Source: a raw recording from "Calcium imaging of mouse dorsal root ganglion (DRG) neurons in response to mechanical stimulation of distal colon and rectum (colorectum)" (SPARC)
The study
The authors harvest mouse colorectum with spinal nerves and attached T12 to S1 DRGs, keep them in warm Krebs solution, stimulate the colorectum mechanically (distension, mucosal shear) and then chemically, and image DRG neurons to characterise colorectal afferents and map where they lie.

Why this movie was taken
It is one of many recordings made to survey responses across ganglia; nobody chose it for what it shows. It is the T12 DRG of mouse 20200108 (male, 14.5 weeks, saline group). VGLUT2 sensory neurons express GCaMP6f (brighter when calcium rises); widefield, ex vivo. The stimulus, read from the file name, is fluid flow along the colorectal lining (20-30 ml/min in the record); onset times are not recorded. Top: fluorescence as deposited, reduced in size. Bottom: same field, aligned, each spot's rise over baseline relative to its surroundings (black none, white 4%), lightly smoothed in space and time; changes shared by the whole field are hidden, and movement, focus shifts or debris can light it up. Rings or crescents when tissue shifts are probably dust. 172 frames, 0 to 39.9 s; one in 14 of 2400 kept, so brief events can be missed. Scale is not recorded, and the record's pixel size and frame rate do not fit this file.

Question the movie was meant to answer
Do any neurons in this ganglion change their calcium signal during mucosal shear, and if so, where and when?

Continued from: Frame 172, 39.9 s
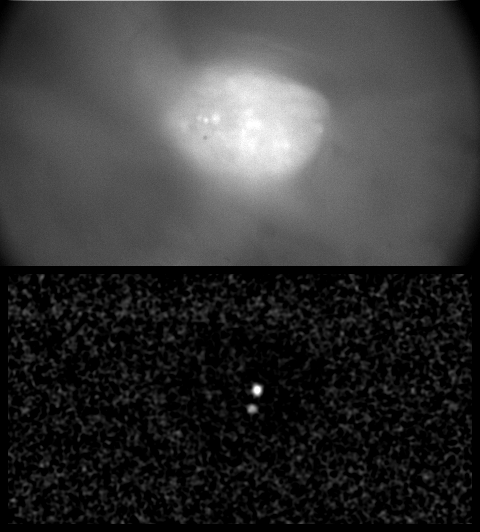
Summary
Sensory neurons fire when their peripheral endings are excited. Spikes that invade the soma admit calcium, which GCaMP6f reports. The ganglion was quiet at first. Weak spots came from about 7 s, a cell inside one long margin fired a short burst at 16.1-18.2 s (about 3%), and the strongest activity followed 19.4 s.

The first interior neuron rose from 19.4 s, stayed loaded with fluctuations until about 30 s and had almost cleared by 32.4 s. The same place lit weakly at 34.1-34.8 and 37.6-38.0 s and clearly from 38.7 s, so one cell probably fired repeatedly. The central neuron rose from 32.2 s and stayed at the map's limit from 33.4 s to the end.

A compact cell near the opposite long margin fired at 14-18 s and in three bursts between 31.3 and 38 s. A blurred spot farther along that margin was active at 8.6-18 s and 24.5-30 s. Rims around 15.2, 22 and 28.7-33.5 s came with a loss of light across the whole field, without tissue shift, and are not neuronal.

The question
Partly. Two interior neurons near the middle of the ganglion clearly change their calcium signal (27.8 and 39.9 s show them). Two more cells do so briefly or repeatedly, one inside each long margin (16.6 s shows both, 34.5 s the compact one). The blurred spot is probable, because it returns in the same place; the first spot at 7-9 s is uncertain. Without flow timing, or proof that these cells supply the colorectum, shear cannot be separated from spontaneous firing. In the distension recording of this same ganglion the two interior neurons and the briefly firing cell stay silent, while the compact cell fires repeatedly.

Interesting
1. The two interior neurons are active here but silent in the distension recording. That would suit mucosal afferents, which in lumbosacral ganglia answer shear but not distension (PMC6513768). Chance timing of spontaneous bursts is the alternative, so confidence is low. Repeated, timed shear and distension steps, then nerve block between gut and ganglion, would separate them.

2. The compact marginal cell fires in both recordings. It could be an afferent sensitive to both stimuli, or an ongoing, intermittent firer. A stimulus-free recording would tell.

3. The two interior neurons are close neighbours, and one rises after the other fades, then both are active. They could share a gut territory. Coupling through glia is less likely at 14.5 weeks, since none was found between neurons and glia in 3-month mouse DRGs (PMC9916822). One handover may be chance. Map each receptive field by local probing.

4. The central neuron stays loaded for over 6 s, suggesting slowly adapting or ongoing firing. Its spike pattern is unknown, because the signal saturates. Longer unsaturated imaging through flow onset and offset, with fibre recording, would test this.

